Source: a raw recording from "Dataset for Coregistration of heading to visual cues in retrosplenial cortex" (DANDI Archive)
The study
The authors image calcium activity in retrosplenial cortex of awake head-fixed mice inside an air-floated circular chamber with wall cues, and ask how this region aligns the sense of heading with visual landmarks. A motor turns the chamber and the mouse walks with the floor, so its heading relative to the cues changes while its head stays still.

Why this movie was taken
It is one of many recordings covering local neurons and incoming axons, and was not chosen for what it shows. Here, axons and boutons from the anterodorsal thalamic nucleus carry GCaMP (6s in the file, 7b in the paper; brighter when an axon is active) in male mouse SKKS092. Identical cues are on opposite walls; lighting is not recorded. Single two-photon panel, 1.09 µm per pixel, 180 frames, 0 to 53.7 s, about 0.3 s apart (3 raw frames averaged, 2x2 binned, lightly smoothed, fixed contrast; no motion or bleaching correction). The chamber is still until 3.8 s, then turns at about 19 degrees/s from 3.9 s to the end. Heading starts at -104 degrees and returns there at 22.8 and 41.7 s. The clip is an excerpt; the picture may be rotated or mirrored.

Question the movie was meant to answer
Does the fluorescence of these axons and boutons change with chamber rotation or heading, and if so, where and when?

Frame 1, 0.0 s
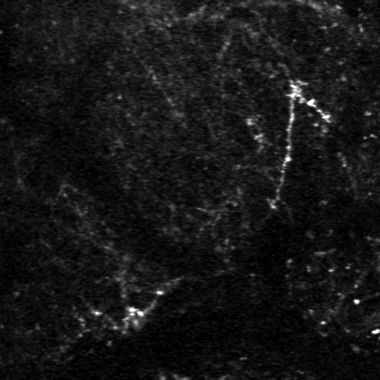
These are the endings of thalamic axons in retrosplenial cortex: thin shafts strung with boutons, whose cell bodies lie out of view in the anterodorsal nucleus. In other work, about half of the units recorded there in mice are head-direction cells [PMC10932540], each firing most over a limited range of headings. Spikes travel down the axon and open calcium channels, and GCaMP brightens as calcium binds, then dims over roughly a second, so fluorescence trails firing. Normally vestibular and movement signals update this compass and visual landmarks anchor it. Here the head is fixed, so turning the chamber tests mainly what visual cues and walking can do; because opposite walls carry identical cues, an axon could respond once per turn or twice.

The chamber is now still at -104 degrees. What looks like one branched axon stands out, with beaded swellings, probably boutons, on a long shaft and a side branch, and a dense cluster where they meet; one frame cannot tell a true branch from two axons that touch. Half-lit boutons sit beside the shaft, a second group of bright varicosities lies in the opposite part of the field, and most other fibers are barely above background. The bright axon may be firing because this heading suits it, but it could simply hold more GCaMP or lie better in focus.

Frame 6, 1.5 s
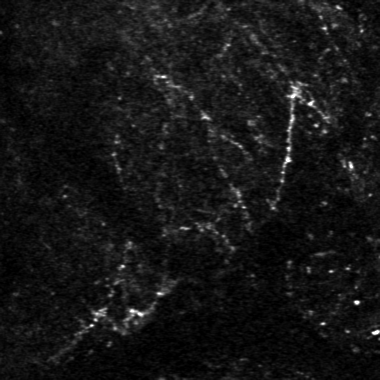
A different set of thalamic axons is becoming active although the chamber has not moved, so this change cannot come from rotation. Faint beaded fibers brighten first, from about 0.6 s. At 1.2 to 1.5 s a long diagonal fiber, a curved one beyond its lower end, and a straight process by the second group of varicosities rise well above background. Each brightens over much of its visible length within a frame or two, as expected if spikes, which cross this field in milliseconds, load whole stretches of axon with calcium.

Meanwhile the branched axon's side branch and the nearby varicosities dim, while its long shaft holds up better. Spontaneous bursts, a change in arousal or walking, or drift of the internal compass could each produce this turnover. A small shift in focal depth could contribute, though steady bright spots elsewhere argue against a large one. Any response to rotation must be judged against these stationary fluctuations.

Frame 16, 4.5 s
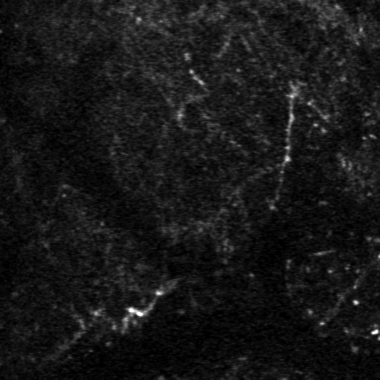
A second turnover of thalamic axons begins before the chamber turns. The diagonal and curved fibers fade from about 2.1 to 3.6 s, a pace that fits calcium clearing and GCaMP dimming after a burst. By 3.0 s a short beaded segment, a hooked fiber beside it and a long thin axon on the opposite side of the field have appeared together, so rotation cannot have recruited them. The tissue moves by less than half a micrometer over this time and distant boutons stay bright, so changing activity explains the turnover better than a focal shift.

As the chamber starts, the diffuse glow of the labelled tissue rises by about 15% within 0.9 s, more where fibers are dense than over the dark vessel-like gap. Many unresolved axons may be firing together, from arousal, walking or moving cues; defocus or stray light could add to it, because the picture softens and slides by about 1 micrometer at 4.5 s. Shaft and side branch dim together in that soft frame, so their drop need not be calcium. The heading has changed only about 10 degrees, little compared with typical head-direction tuning, so heading itself is an unlikely cause.

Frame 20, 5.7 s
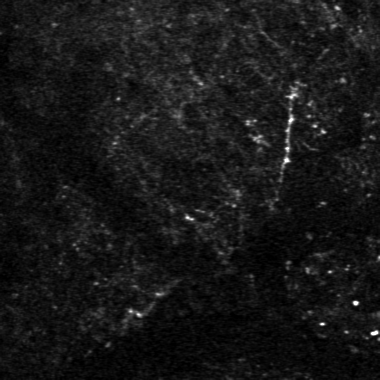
A third set of thalamic boutons lights up as the chamber has turned about 33 degrees, while fibers active around motor onset go quiet. The hooked fiber, its beaded neighbor and the long thin axon opposite fade over one to two seconds, as the kinked varicosities dim, consistent with calcium clearing after firing stops. The clustered boutons beside the long shaft, which had lost most of their signal while the chamber stood still, recover by 5.1 s and strengthen, and a compact pair farther away appears abruptly at 5.4 s.

This timing would suit head-direction axons whose preferred headings are being approached, but the cluster's earlier fading at a fixed heading shows it also varies without any turn, and focus may contribute. Beads sharpen across distant parts of the field, and the shaft's upper stretch regains its brightness while its far end lags, whereas spikes should load calcium along the whole process. Repetition is the better test: heading-tuned boutons should brighten again near 24.6 s, or already near 15 s if the identical opposite cues evoke two responses per turn.

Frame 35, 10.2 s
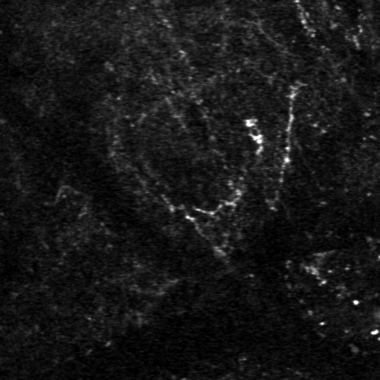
The thalamic boutons beside the long shaft become progressively more active over about 4.5 s, while the chamber turns from roughly 33 to 119 degrees. They climb gradually and are brightest now, so the repeat times I set at 5.7 s were too early: a once-per-turn response should return near 29 s, and a twice-per-turn one near 20 s. This slow ramp suits a head-direction axon nearing its preferred heading, because in other work such tuning spans tens of degrees. A curved fiber rises in step with the cluster throughout, and faint beads lie between them, so both probably belong to one axon.

Other axons behave differently. A long beaded fiber flares near 7.8 s, along a path unlike the diagonal fiber of 1.5 s, and fades over one to two seconds. A second long beaded axon, ending in a forked chain of varicosities, builds from about 8.4 to 9.9 s, and a beaded fiber at the field's edge joins it. Steady bright spots elsewhere argue against one large focal shift until 9.9 s, though they and the shaft dip slightly by 10.2 s.

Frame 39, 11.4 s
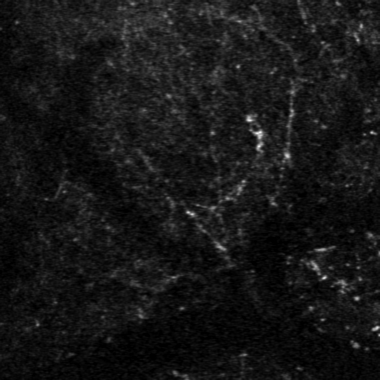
The brain tissue slides by about 5 micrometers between 10.2 and 11.4 s, so the dimming of the thalamic axons now cannot be read simply as falling activity. The clustered boutons beside the shaft stay near their highest level until 10.8 s, then lose about a quarter of their signal by 11.4 s, when the chamber has turned about 142 degrees. The long shaft, the curved fiber and the beaded fiber at the field's edge drop too, and the bright boutons I relied on as steady lose almost half.

A head-direction axon passing its preferred heading would lose calcium this way, but axons with different preferences should not fall together within 0.6 s, and the beads soften as the field moves. Walking or a postural jerk could push the brain out of the focal plane like this. No other set of fibers clearly takes over at 11.4 s, as a switch in firing would have produced.

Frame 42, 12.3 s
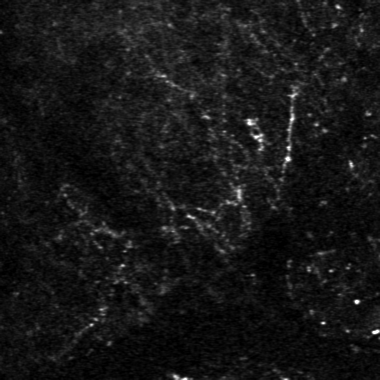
The thalamic arbor that was active at 1.5 s lights up again, about 160 degrees into the turn. The diagonal fiber, its short offshoot, the curved process beyond its lower end and the straight beaded process by the second varicosity group all rise two- to threefold within one 0.3 s step at 12.3 s, and an upright process between them joins. So many pieces brightening together in the same pattern suits one widely branching axon, or axons sharing an input such as arousal or walking.

The tissue has also moved back toward its earlier position and looks crisp again, which sharpens other fine boutons across the field. But these fibers were dark at 10.2 to 10.5 s in nearly the same position, so calcium entry explains them better than focus alone. The heading is now about 56 degrees, far from the -104 degrees at their first flare and not half a turn from it either, which argues against simple once- or twice-per-turn tuning. The shaft and its neighboring cluster recover with the sharper view, so their dimming at 11.4 s no longer looks like an axon leaving its preferred heading.

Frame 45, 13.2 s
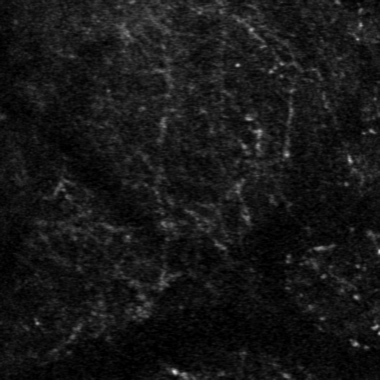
The thalamic axons are probably being carried through the focal plane as the brain moves inside the skull, rather than all changing their firing. The fine boutons that appeared at 12.3 s hold almost unchanged at 12.6 s, smear together at 12.9 s, and by 13.2 s have largely given way to other fibers: a diagonal pair beyond the long shaft's upper end and a long upright process on the far side of the clustered boutons. The shaft's end bead shifts slightly along its axis, and the cluster loses its ring shape while a bead appears beside it. Calcium clearing can dim an axon but cannot move or reshape it; walking or a postural jerk could.

The chamber has turned about 178 degrees, so the identical opposite cues should nearly reproduce the starting view. The shaft, bright at the start, is now dim, but with the plane displaced this does not count against twice-per-turn tuning.

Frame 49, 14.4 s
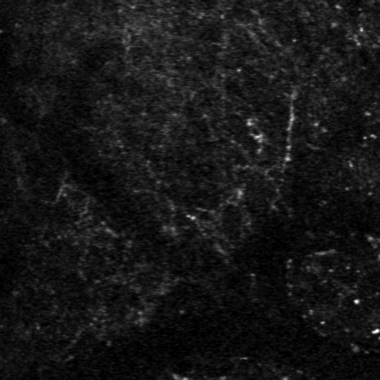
The displaced brain tissue settles back, bringing the thalamic axons into better focus. It returns by about 4 micrometers between 13.5 and 14.4 s; the long shaft strengthens over the same second, small beads resolve along it and fine branches beyond its end bead become traceable. Meanwhile the extra bead beside the clustered boutons, the upright process on their far side and the diagonal pair above the shaft fade over about 0.6 to 1.2 s. Some of that loss could be calcium clearing, but its coincidence with the return favors movement, slower here than the jerk near 12.9 s.

The shaft's rise along its whole visible length could also include renewed firing. The chamber has turned about 200 degrees, so the view should resemble that near 4.9 s, when this axon was somewhat brighter than now; because both moments follow a tissue movement, the comparison says little about a twice-per-turn response. The compact pair of boutons first seen at 5.4 s doubles in brightness from 13.2 to 14.4 s, most likely by coming back into focus with the rest.

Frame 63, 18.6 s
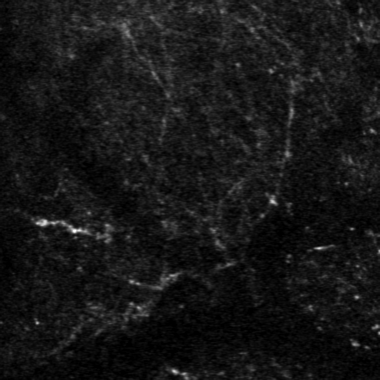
The same thalamic arbor seen at 1.5 and 12.3 s probably fires a third time before the tissue moves again. From a soft view at 15.0 s, its straight beaded process, its diagonal fiber with the short offshoot and its upright process emerge by 15.9 s, peak at 16.2 to 16.5 s and lose most of the gain by 18.0 s, a fast rise and slower fall that suit calcium entry and clearance. The bright boutons beyond the vessel-like gap sharpen during the rise, so a clearing view adds to it, but they and the shaft remain bright while the arbor fades. This flare comes about 80 degrees after the last, at a third, unrelated heading of 136 degrees.

By 18.6 s, about 280 degrees into the turn, a kinked varicose process has brightened. It was already rising at 18.0 to 18.3 s, so firing may contribute, but at 18.6 s the tissue jumps by about 5 micrometers: the shaft dims, those reference boutons weaken, and smoother processes replace beads. The boutons beside the shaft, which a twice-per-turn response should now be raising, remain faint; the changed plane weakens that negative result.

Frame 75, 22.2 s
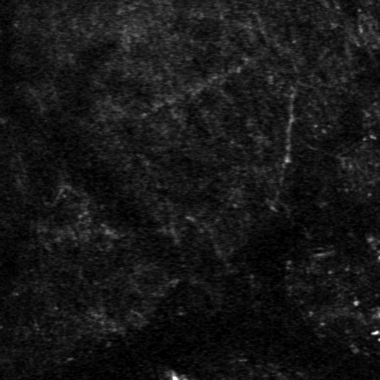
The brain now stays displaced by about 5 micrometers until 21.9 s, and within this shifted plane separate thalamic axons probably fire briefly. The kinked varicose process loses about half its signal over 1.2 s after 18.6 s, a pace consistent with calcium clearing. At 20.1 s a string of boutons in a different part of the field brightens about fivefold in one 0.3 s step, peaks by 20.7 s, then dims. Its rise happens without any further slide, so calcium entry is likely. The tissue is smeared at 21.0 s, and a long beaded fiber appears along its whole length at 21.6 s.

At 22.2 s the tissue springs back; the string is nearly gone, partly because the plane changed, while the long fiber can still be traced. The boutons beside the shaft show no slow climb around 20 s, but the displaced plane makes this a weak test of a twice-per-turn response. The chamber has turned about 348 degrees, nearly restoring the starting heading. The shaft is visible, but its side branch, cluster and the second varicosity group stay weak, giving little support for heading tuning there, unless the altered plane hides it.

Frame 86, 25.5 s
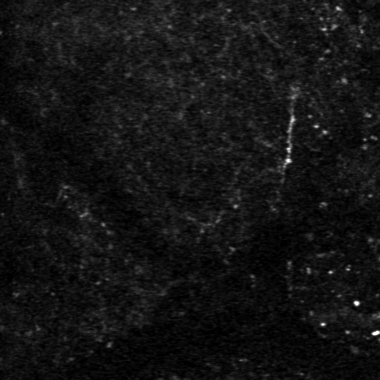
A tissue movement sharpens the view of the thalamic axons, with a short burst of firing probably on top. The long beaded fiber keeps fading and is nearly gone by 23.4 s, a pace that fits calcium clearing. Between 23.4 and 24.0 s the tissue slides by about 2 micrometers and the shaft and the boutons beyond the vessel-like gap strengthen together, so they probably came into better focus; a bright structure cut by the field's edge fades as part of it slips out of view. From 24.0 s those boutons and the shaft stay bright and beaded, but a string of varicosities and a curved process below the shaft's end bead appear at 24.0 to 24.3 s and weaken by 25.5 s. With the reference boutons steady, that fading more likely reflects falling calcium.

The chamber is now about 50 degrees into its second turn. The shaft is bright over these headings, as it was at the same headings near 5 to 6.5 s, but it was just as bright before the chamber turned, so this agreement is no evidence of tuning. The once-per-turn test of the boutons beside it, near 29 s, is still to come.

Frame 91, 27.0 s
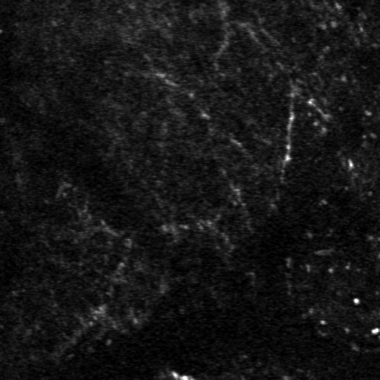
The recurring thalamic arbor fires again, and this is the clearest case so far for activity rather than movement. Little changes until 25.8 s. At 26.1 s the diagonal beaded fiber, the chain of varicosities at its lower end and the straight process in the opposite part of the field all emerge, and they strengthen through 26.4 s, in the same pattern as at 1.5, 12.3 and 16.5 s. The shaft and the boutons beyond the vessel-like gap keep their position and nearly all their brightness, so calcium entry explains this better than a focal shift. The repeated pattern suggests one branching axon, or several that share an input such as arousal or walking.

The side branch that seemed to belong to the shaft's axon also flares at 26.4 s, roughly eightfold, while the shaft stays level, so the two may be separate axons.

The chamber is about 62 to 82 degrees into its second turn. This flare falls about half a turn after the one at 16.5 s, but the arbor's earlier flares do not fit that rhythm and it was quiet half a turn before 16.5 s, so twice-per-turn tuning is not supported. By 27.0 s the tissue slides by about 2 micrometers and beads soften, so the initial dimming is ambiguous.

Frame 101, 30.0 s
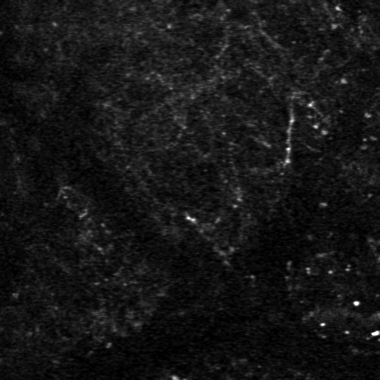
The thalamic arbor that lit up near 26 s now falls quiet, which supports a burst of firing. The long diagonal fiber loses most of its signal between 27.0 and 27.9 s and is barely traceable by 28.5 s, while the varicosities below the shaft fade more slowly. The tissue softens at 27.9 s, but when the shaft and distant reference boutons are crisp again at 28.5 s the diagonal does not return, so calcium clearance explains its loss better than focus alone. A beaded segment far above the shaft meanwhile builds to a peak at 28.5 s, and the former side branch brightens with it, while the shaft barely changes; these two may be parts of one axon.

The once-per-turn test falls here, at about 120 degrees into the second turn. The boutons beside the shaft stay near background, with no slow climb like the one peaking at 10.2 s. This weakens heading tuning there, unless the plane differs.

From 29.4 to 30.0 s the compact pair of boutons that lit up at 5.4 s flares again, about fivefold. Firing is possible, but the tissue slides by 2 to 3 micrometers and beads sharpen at the same time, so a focal shift may contribute. Its two onsets are about 460 degrees of turning apart, which fits neither rhythm.

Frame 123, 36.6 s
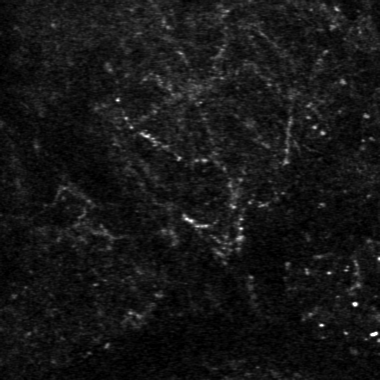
Thalamic axons probably take turns firing here. The beaded segment far above the shaft flares to its highest level at 30.6 s, with the former side branch rising at 30.3 s, and has lost most of its gain by 33.3 s, a pace that suits calcium clearing. The side branch brightens once more at 32.1 s without it, so the pair are not perfectly tied. Varicosities below the shaft's level then climb from 33.3 s, and by 35.1 s a long beaded axon is lit down to its forked chain. The reference boutons change little and stay in place, favoring calcium entry over a focal shift.

At 35.1 s the chamber is about 236 degrees into its second turn. This long axon follows a different path from the arbor that flared at 16.5 and 26.4 s, so those times say nothing about its tuning; it matches the forked axon lit near 9.9 s, which was one and a third turns earlier. That fits neither a once- nor a twice-per-turn response.

By 36.6 s the upper part of that axon has dimmed, while a differently angled beaded fiber, the compact pair's curved process and distant branches stand out. The reference boutons are steady, so turnover in firing is likely, though the shaft has begun a slow fade that local drift could cause.

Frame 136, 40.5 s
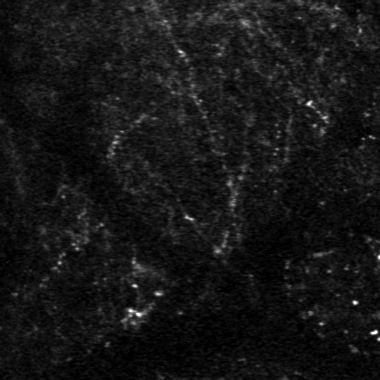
Thalamic axons keep taking turns firing, and one returns too soon for a simple once- or twice-per-turn rhythm. The differently angled beaded fiber dims through 37.2 and 37.8 s and is nearly gone by 38.4 s, while the compact pair and its curved process fade more slowly. With the reference boutons still bright, calcium clearing is likely. A curved beaded fiber meanwhile emerges by 37.2 s and outlasts it.

By 39.0 to 39.3 s the long beaded axon lit at 35.1 s brightens again along the same path down to its forked varicosities, then weakens by 40.5 s. Only about 74 degrees separate these appearances, so repeated bursts, or movement through focus, fit better than heading; beads were softer near 38 s, but the reference boutons stayed bright.

At 40.5 s, about 20 degrees short of the starting heading, the former side branch beside the shaft's upper end flares within one 0.3 s step, and the second varicosity group completes a rise begun near 39.3 s. Firing is likely for the side branch because it is so abrupt; the reference boutons dip by about a fifth and the field slides by less than a micrometer, so movement may contribute. The shaft keeps fading slowly while its side branch flares, which again suggests two separate axons.

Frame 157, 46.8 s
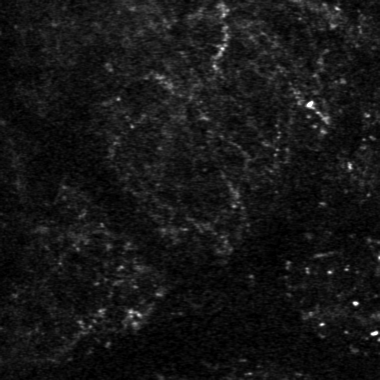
Thalamic axons probably fire in two bouts here, about 100 degrees apart. The former side branch strengthens to 41.4 s, together with faint fibers leading toward it and a straighter stretch that continues the curved fiber already lit since about 37 s. Branches above the second varicosity group follow by 42.6 s, when the long forked axon also brightens a third time. Most of these dim by 43.8 to 45.6 s while the field barely moves, which favors falling calcium, although a smooth band that comes and goes beside the reference boutons, and their dimming by about a fifth, leave some focal drift possible.

The chamber regains its starting heading at 41.7 s, and several of these structures are bright as it does. Yet the view near 22.2 to 22.8 s, at about the same heading, showed little such response, and the side branch flares again at 46.8 s, about 97 degrees into the third turn. Repeated bursts fit better than once- or twice-per-turn tuning.

At 46.8 s the beaded segment far above, last brightest at 30.6 s, lights up with the side branch, and the diagonal fiber and straight process of the recurring arbor begin to return as the long axon's upper stretch disappears. With the reference boutons steady, turnover in firing is likely. The shaft has sunk close to background.

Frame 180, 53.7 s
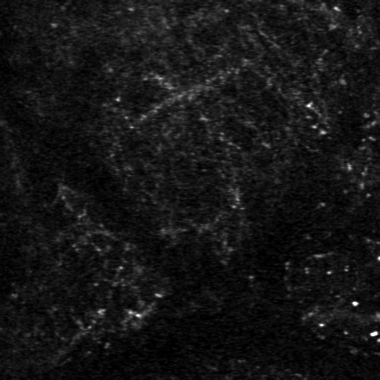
Thalamic axons again fire in turn, within tissue that moves only slightly. The recurring arbor reaches its fifth flare near 47 s. By 48.0 s the long forked axon has relit, along with a curved bouton row toward the opposite side of the field. Both are much dimmer at 49.2 s while the reference boutons hold steady, as calcium clearing would produce. By 50.4 s a straight process crosses the long axon's path. It looks fainter at 51.3 s, returns by 51.6 s and weakens by 53.7 s; smooth bands come and go beside the reference boutons, so focus may shape this one. At 51.9 s the arbor flares a sixth time, with the side branch, then both fade.

The long axon's flare falls about 120 degrees into the third turn. It was bright near that heading in the first turn but silent in the second, so this is no reliable once-per-turn response. The arbor's six flares, at about 1.5, 12.5, 16.5, 26.4, 47 and 52 s, scatter over headings and suit bursts better than tuning.

Overall, fluorescence changes often, but it began changing before rotation and no visible axon repeats consistently with heading. Under three turns with a moving focal plane cannot exclude tuning; arousal or walking remain plausible drivers, unmeasured here.

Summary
Thalamic axons carry spikes, and probably heading signals, into retrosplenial cortex. Calcium entering with those spikes brightens GCaMP in shafts and boutons, then clears over a second or two. Here small sets of axons light up and fade in turn, starting before rotation: one widely branching arbor flares at 1.5 s and other fibers at 3.0 s, in still tissue. As the chamber starts turning at 3.9 s, the diffuse glow of the tissue rises by about 15% within 0.9 s. Boutons beside the long shaft then climb slowly to a peak near 10.2 s, but do not repeat that climb one turn later. The arbor recurs in the same pattern near 12.5, 16.5, 26.4, 47 and 52 s; a long forked axon flares near 9.9, 35.1, 39.0, 42.6 and 48.0 s. The 26 s event is the clearest burst of activity, because the shaft and distant boutons stayed steady. The tissue slides by about 5 micrometers near 11.4 and 13.2 s and again from 18.6 to 21.9 s, which obscures activity then. The shaft fades slowly to near background by about 42 s, from drift or falling activity, while distant boutons remain bright.

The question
The movie answers partly. Fluorescence changes often, and the diffuse rise at motor onset is the fastest in the clip. In three of four other axon recordings of this study the onset rise is also the fastest in the clip, but not in the fourth or in one cell-body recording. Arousal, walking, visual motion, tissue movement or stray light could contribute, so rotation itself is not shown to be the cause. I cannot tie individual axons to heading. Turnover at 1.5 and 3.0 s shows rotation is not required, and activity across the field is no more alike one turn or half a turn later than at other intervals. The best heading candidate is the boutons beside the shaft: half their peak at 0.0 s, dim by 4.5 s at nearly the same heading, strongest at 10.2 s (about 120 degrees), yet near background at 29 to 30 s, when that heading returned. They also showed no climb near 20 s, though the tissue was displaced. The arbor's six flares fall at scattered headings. Under three turns, a moving focal plane and unmeasured walking mean tuning remains possible.

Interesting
1. The boutons beside the shaft and a curved fiber ramp together over about 4.5 s, once. Their axon may be heading-tuned with an internal compass that drifts without normal head turning, or may simply follow arousal. In rats, anterodorsal head-direction cells under disorienting rotation keep firing but lose direction specificity, though landmarks help keep preferred directions stable [PMC9770022]. Low confidence. Many turns with motion-corrected imaging, plus simultaneous anterodorsal recordings to decode compass drift, would separate these.

2. The side branch and shaft that look like one axon at 0.0 s later part company: the branch flares at 26.4, 30.3, 41.4, 46.8 and 51.9 s, often with a beaded segment far above, while the shaft stays level or fades. Two axons that touch explain this more simply than spike failure at a branch point. Moderate confidence. Sparse labelling or a calcium-independent label imaged in depth would test it.

3. The same widely spread pieces brighten together six times. They may be one branching axon, or several sharing an arousal or walking input. Moderate confidence that this is activity, low in its cause. Pupil and treadmill recordings, with sparse labelling to trace axons, would distinguish these.

